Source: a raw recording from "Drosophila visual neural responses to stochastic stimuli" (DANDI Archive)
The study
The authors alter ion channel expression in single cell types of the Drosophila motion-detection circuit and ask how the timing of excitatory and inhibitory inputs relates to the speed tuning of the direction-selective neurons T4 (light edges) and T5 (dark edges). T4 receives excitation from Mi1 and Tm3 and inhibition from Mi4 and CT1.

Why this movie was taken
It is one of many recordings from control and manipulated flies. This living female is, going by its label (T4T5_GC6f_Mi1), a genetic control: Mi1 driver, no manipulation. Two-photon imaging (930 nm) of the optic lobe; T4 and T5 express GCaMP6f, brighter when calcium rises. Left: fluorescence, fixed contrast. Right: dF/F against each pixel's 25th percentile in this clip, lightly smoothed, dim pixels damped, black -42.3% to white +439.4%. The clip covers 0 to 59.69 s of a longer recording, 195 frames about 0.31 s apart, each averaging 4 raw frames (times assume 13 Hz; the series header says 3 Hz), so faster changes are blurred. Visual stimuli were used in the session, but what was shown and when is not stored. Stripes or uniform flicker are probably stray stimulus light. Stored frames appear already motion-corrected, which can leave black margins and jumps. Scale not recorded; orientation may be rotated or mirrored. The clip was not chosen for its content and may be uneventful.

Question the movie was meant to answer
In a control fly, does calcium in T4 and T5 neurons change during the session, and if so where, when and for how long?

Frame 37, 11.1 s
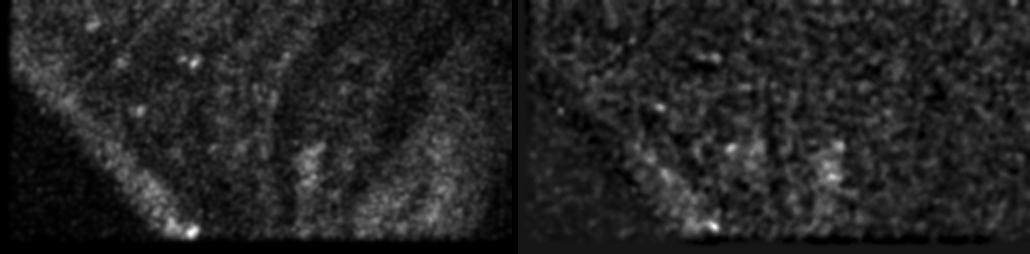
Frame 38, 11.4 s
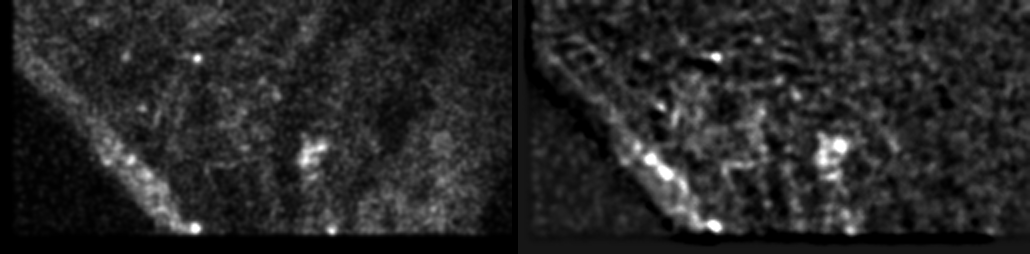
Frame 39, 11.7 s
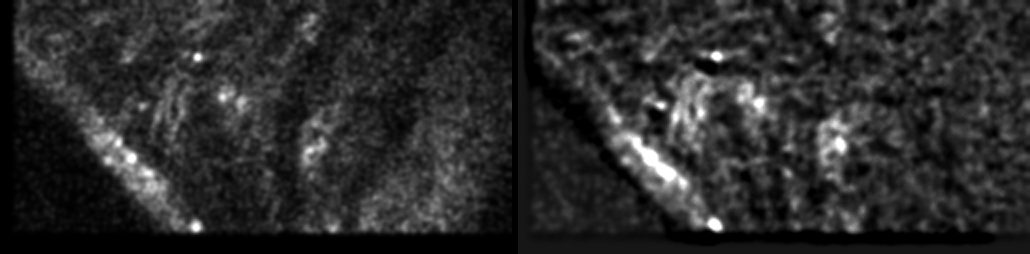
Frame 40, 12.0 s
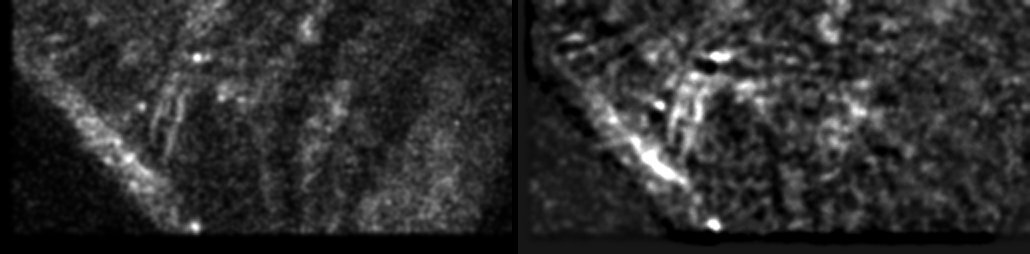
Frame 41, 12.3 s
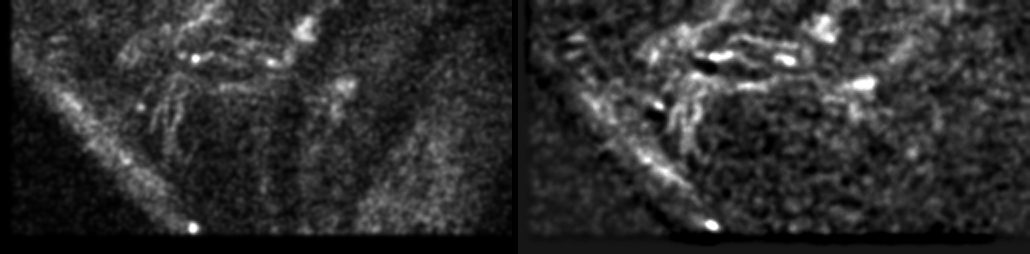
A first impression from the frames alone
A stationary patch, sometimes paired, recurs at the same mid-field site before bright sweeps. Frames: an elongated patch and a diffuse partner are raised at 32.3 s, before the edge patches are strong, and again at 56.3-57.8 s, before patches appear at the cut-off edge at 58.5 s. They lie at nearly the same positions and do not travel. The notes also record a small elongated mid-field patch at 8.6-8.9 s before the first sweep. The onsets are about 24 s apart, matching a bright-plus-dark cycle. Inference: these columns may respond to an edge appearing on a part of the screen, have a different preferred direction, or be driven by a wide-field luminance change. A single travelling edge does not explain them, because they lead activity at the entry side.

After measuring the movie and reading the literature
Fixed patch brightens at two bright-phase onsets
In one control fly, a small fixed patch of motion-sensing nerve endings brightened clearly at two of three bright-phase onsets, once about two seconds before a wave of activity entered the picture, but the cause is untested and only one of four usable other flies clearly showed something similar.

First, what could not be tested: the stimulus, screen geometry, receptive fields and layer identity are not stored, and the clip has only three light onsets. The cause is therefore untested.

T4 and T5 terminals report moving light and dark edges. Here calcium waves run along bands of tissue at about 29 px/s, upward near 11 and 24 s and downward near 34 and 47 s. Stray light ramps up slowly in the first and third and falls in the others, suggesting alternating light and dark edges (inference).

The stationary patch is real. It clears 3.5 MAD at 2 of 3 light onsets, 0 of 2 dark onsets and 0 of 70 quiet frames. The two events overlap by 0.87 and do not travel. Only at 56.3 s is the lead over the visible sweep clear, about 2.2 s, and the partner strong. At 32.3 s top-edge activity is already present. Little displacement and stable structure make drift unlikely.

Several measurements go against the first reader. The brightest spots at 8.6-8.9 s are elsewhere; the patch is at most weakly raised there, 1.6 MAD, although its masks exceed every quiet window. The cycle appears to be about 48 s, not 24 s, so the 8 s and 56 s onsets look like the same stimulus, answered very differently. The patch also rises in both downward sweeps through its level and not clearly in the two complete upward ones. A single preferred direction cannot easily explain its rise at 56.3 s, before an upward sweep.

I also narrow my own first account. Measured against each fly's quiet periods, only 1 of 4 testable movies, rec_15983366, clearly repeats early activity at light onsets. It does so in 3 of 3, at shared sites for the 8 s and 56 s onsets, but its dark windows also pass. The other three pass in 0 of 9 light windows.

The best guess, about 0.4, is ordinary: terminals in the patch see the light edge begin on another part of the screen. Variable or spontaneous activity stays at about 0.3, and a luminance response at about 0.2. The last is weakened by the absence of a stray-light step and by control T4/T5 hardly responding to full-field flashes in PMC13211874, the nearest paper opened.

Frame averaging blurs timing but is unlikely to create the patch. Cropping and excerpting limit the claim: 'before the sweep' means before the visible sweep, in 60 s of one plane. The source paper could not be opened. What remains is a small, single-fly observation with no new principle.

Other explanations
(1) Onset or luminance response, about 0.2. For: fixed site, light and not dark. Against: no stray-light step; P rises at 56.3 s before stray light is detectably up at 57.2 s (noisy estimate); control T4/T5 hardly respond to full-field flashes (PMC13211874).
(2) Trial-variable, spontaneous or state-dependent activity, about 0.3. For: weak or absent at 8.6 s; n=2; quiet-period activity exists in three flies (maxima 3.8, 3.05 and 4.39% of pixels in 330, 718 and 761). Against: no quiet-period event at P in this fly.
(3) Motion, focus or processing artefact, about 0.05. Against: local 60-140% change with little displacement. No structural channel, so brief axial motion is not excluded.
(4) Something else, about 0.05.
The first reader's claim that a single travelling edge cannot explain it is not established: the field is cropped, and an edge may activate cells outside it first.

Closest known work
Nearest: PMC13211874 (opened, passages). Same: GCaMP6f-type imaging of T4/T5 terminals, light edges in four directions, onset responses tested by layer; controls hardly respond to full-field flashes. Different: ROI averages; no fixed early patch found in the passages read.
PMC5582866 (opened, passages): layers and preferred directions, T5 responses to local flicker. Differs: telescopic local stimuli.
PMC5047565 (opened, passages): fixed response regions that differ with motion direction. Differs: gratings, no timing against a sweep.
PMC8371135 (opened, passages): T5 inputs, background only.
Left as new: only a single-fly example of a fixed patch at 2 of 3 light onsets. No new principle.

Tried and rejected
Withdrawn from my first version: 'four of five other movies' and 'almost none at dark onsets'. Under a quiet-window control, percentages of pixels above z=6 as light 8/32/56; dark 20/44; quiet maximum were: main 0.44/0.44/1.81; 0.28/0.00; 0.27. 366: 2.95/0.85/2.52; 0.30/1.32; 0.24 (its 44 s window may include the start of the dark sweep). 330: 0.70/0.83/0.38; 0.00/0.48; 3.8. 718: 0.14/0.00/1.75; 0.00/0.27; 3.05. 761: 0.99/2.03/0.31; 0.46/0.72; 4.39. Using the looser quiet 95th percentile, 330 passes 2 of 3, 718 1 of 3, 761 0 of 3.
Rejected: a clear same-site event at 8.6-8.9 s; strict 24 s recurrence; drift as cause; a visible wide-field light step; cycle 5 as a new direction.
Limits: in 330, 36 of 195 frames correlated poorly after repaired registration and were dropped. 419 unusable.
Cross-time masks against repetition: main 8 s mask scores -0.2 at 56 s; 718 8 s mask -0.4 at 56 s; 330 32 s mask 0.2 at 56 s, all inside the quiet range. In favour, above all quiet windows: 330 8 s mask 2.8 at 56 s, 718 56 s mask 2.5 at 8 s, 761 56 s mask 3.5 at 8 s.
Processing: averaging 4 raw frames and smoothing blur onset times but cannot easily make a fixed patch last 3-6 stored frames; the 25th-percentile baseline scales it but P baseline is stable (102-112). Excerpting matters more: 60 s of a longer recording gives only three light onsets, and the cropped single plane means 'before the sweep' is only before the visible sweep.

